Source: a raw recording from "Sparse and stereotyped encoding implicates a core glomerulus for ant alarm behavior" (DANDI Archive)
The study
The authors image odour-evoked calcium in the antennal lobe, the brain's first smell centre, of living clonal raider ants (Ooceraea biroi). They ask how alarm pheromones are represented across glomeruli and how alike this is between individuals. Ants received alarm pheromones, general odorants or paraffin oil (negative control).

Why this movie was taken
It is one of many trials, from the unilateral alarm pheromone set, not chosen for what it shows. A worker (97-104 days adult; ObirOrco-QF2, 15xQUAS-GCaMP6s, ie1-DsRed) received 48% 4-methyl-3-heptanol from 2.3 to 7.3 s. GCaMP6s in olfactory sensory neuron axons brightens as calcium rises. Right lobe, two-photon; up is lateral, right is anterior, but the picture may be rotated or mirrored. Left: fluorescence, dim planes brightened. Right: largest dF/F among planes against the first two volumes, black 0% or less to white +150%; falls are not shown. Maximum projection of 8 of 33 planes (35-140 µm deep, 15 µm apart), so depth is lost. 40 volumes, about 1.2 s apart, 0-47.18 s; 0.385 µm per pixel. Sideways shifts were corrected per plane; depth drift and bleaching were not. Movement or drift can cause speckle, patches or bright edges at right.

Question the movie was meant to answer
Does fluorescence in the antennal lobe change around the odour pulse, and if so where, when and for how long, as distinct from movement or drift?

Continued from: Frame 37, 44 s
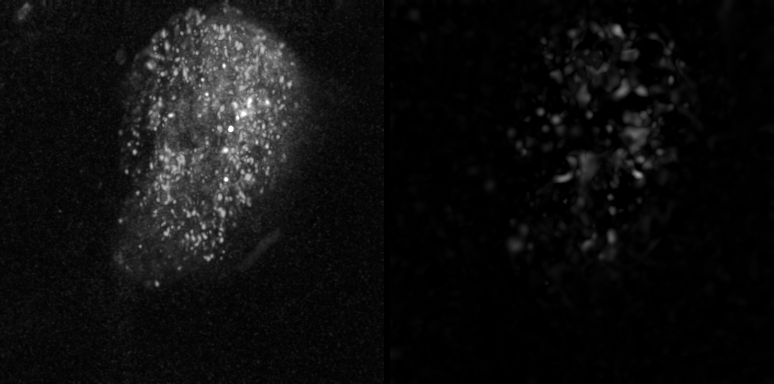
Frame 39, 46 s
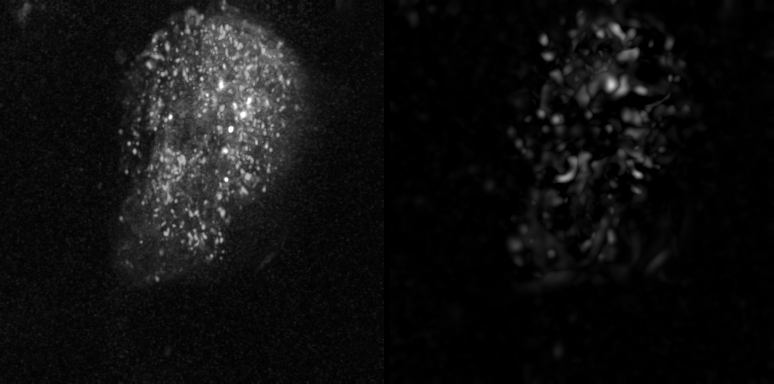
The candidate glomerulus loses its ring again, about 39 s after the alarm pheromone ended. By 45 s its medial rim has largely gone, leaving a band along its lateral side that is slightly dimmer at 46 s; the paired patch bordering it laterally persists. The uneven loss again points to a changed sampling depth. But the glomerulus is now no brighter than its immediate surroundings, after a decline over more than 20 s, so its sensory calcium has probably returned close to baseline.

The tissue is clearly moving. A broad band medial to the ring appears at 45 s and breaks up by 46 s, when the medial edge returns and the thin structure outside the lobe shortens in raw fluorescence. The posterior-medial arc lengthens again.

The strongest signal is now a compact spot in the lateral lobe, which emerges at 45 s and more than doubles at 46 s, with a growing bright point at the same place in raw fluorescence. Spontaneous terminal activity is possible, but so is a bright structure entering focus, and the timing makes direct odour recruitment improbable.

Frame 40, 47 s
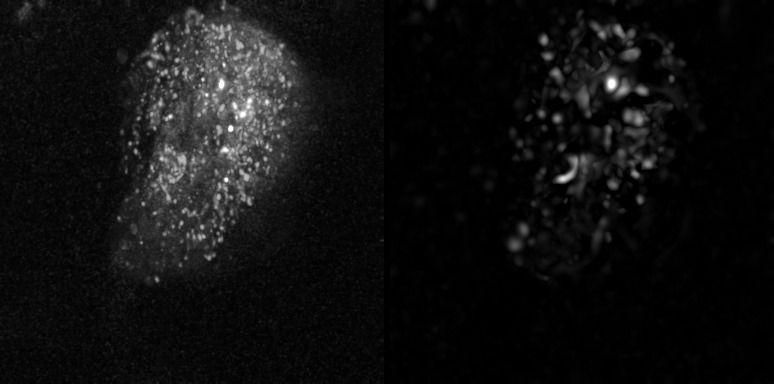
The candidate glomerulus ends the recording without its full ring, about 40 s after the alarm pheromone stopped. Only its lateral band and some uneven fragments remain, no brighter on average than the tissue around them, while the paired patch bordering it laterally brightens slightly. Its calcium signal rose from 8.5 to 12 s, stayed high with dips to about 23 s, then fell to half by about 33 s and has now essentially gone. This course is still the best candidate for odour-evoked sensory input. Depth changes blur the exact end, but not the general decline.

The tissue probably shifts once more: the medial edge and the thin structure outside the lobe vanish together, the latter in raw fluorescence too. The posterior-medial arc brightens as the curled structure beside it becomes clear again in raw fluorescence, further supporting displacement.

The compact lateral spot keeps rising, now for a third volume, although the medial edge came and went meanwhile. A bright point at the same place enlarges in raw fluorescence. Spontaneous terminal calcium and a structure entering focus are both possible. No broad, sustained recruitment of glomeruli can be established in this trial.

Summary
Olfactory sensory neurons send axons from the antenna to glomeruli in the antennal lobe, where GCaMP6s reports calcium in their terminals. Odour should open receptor-Orco channels, drive spikes and raise this calcium. At rest (0 s) the lobe was nearly quiet. Scattered signal at 2.4 s came too early and too broadly to read as odour input. By about 5 s, during 4-methyl-3-heptanol, a compact mid-lobe patch appeared. At about 8.5 s, just after offset, a stronger ring arose beside it and climbed to about +100% dF/F by 12 s. It stayed high, with dips, and was strongest at 22-23 s. From about 27 s it faded, reaching half by about 33 s, breaking up first at 41 s and matching its surroundings by 45-47 s. Meanwhile a medial edge, a structure outside the lobe, bands and a crescent came and went together or in turn, as the tissue moved. The likeliest account is slow, local sensory recruitment that outlasted the odour and then died away, blurred by changing depth.

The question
Mostly answered for one place. Fluorescence rises around the pulse most convincingly in one mid-lobe glomerulus, or two neighbours. An uncertain patch starts about 2.5 s after odour onset; the ring starts by 8.5 s, holds to about 29 s and decays over the next 15 s. No other region of that size in the lobe held comparable signal. It does not follow the recurring movement: with the same landmarks in view it was strong at 23 s and two fifths weaker at 30 s. In a second 48% trial in this ant, the matching place also began to rise at about 8.5 s, peaked at 13-21 s and had largely faded by 36-40 s in quiet volumes. At 3% a smaller rise near it began at about 9.7 s, though that trial aligns less securely. This repetition favours calcium over chance drift. The second 48% trial also showed early lateral and medial signals absent here, so the full response pattern is not settled. The medial edge, crescent and spots elsewhere are better explained by movement. A paraffin-oil trial was not available for comparison.

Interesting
1. The ring rose mainly after offset and lasted about 30 s. Lingering odorant, prolonged firing or an off response could explain this; Drosophila sensory axons show prolonged and off responses to some odours [PMC5960692]. Confidence in a late, long signal is moderate to high, in its cause low. Measuring odour at the antenna and varying concentration and pulse length would test it.

2. The ring had a dim core in most volumes. In honeybees and flies sensory terminals fill a glomerulus's outer rind and spare the core [PMC3807565]. I am moderately sure of the pattern but less sure of its cause, because the core changed with probable shifts. Finer depth sampling, then synaptic and axonal staining of the same lobe, would test it.

3. Recruitment was sparse: one or two of about 500 glomeruli. In another study of this species, alarm pheromones likewise activated only a few glomeruli, two of which became more responsive with age [PMC11265976]. Whether this ring is one of those cannot be told here. Registering it to an atlas and testing 4-methyl-3-heptanone would.

4. The early patch faded as the neighbouring ring grew. Two receptor types may respond with different delays, or one glomerulus may have changed depth. Confidence is low, since a bright structure beside the patch reappears whenever the tissue shifts. Plane-by-plane traces registered to a calcium-insensitive label would separate these.

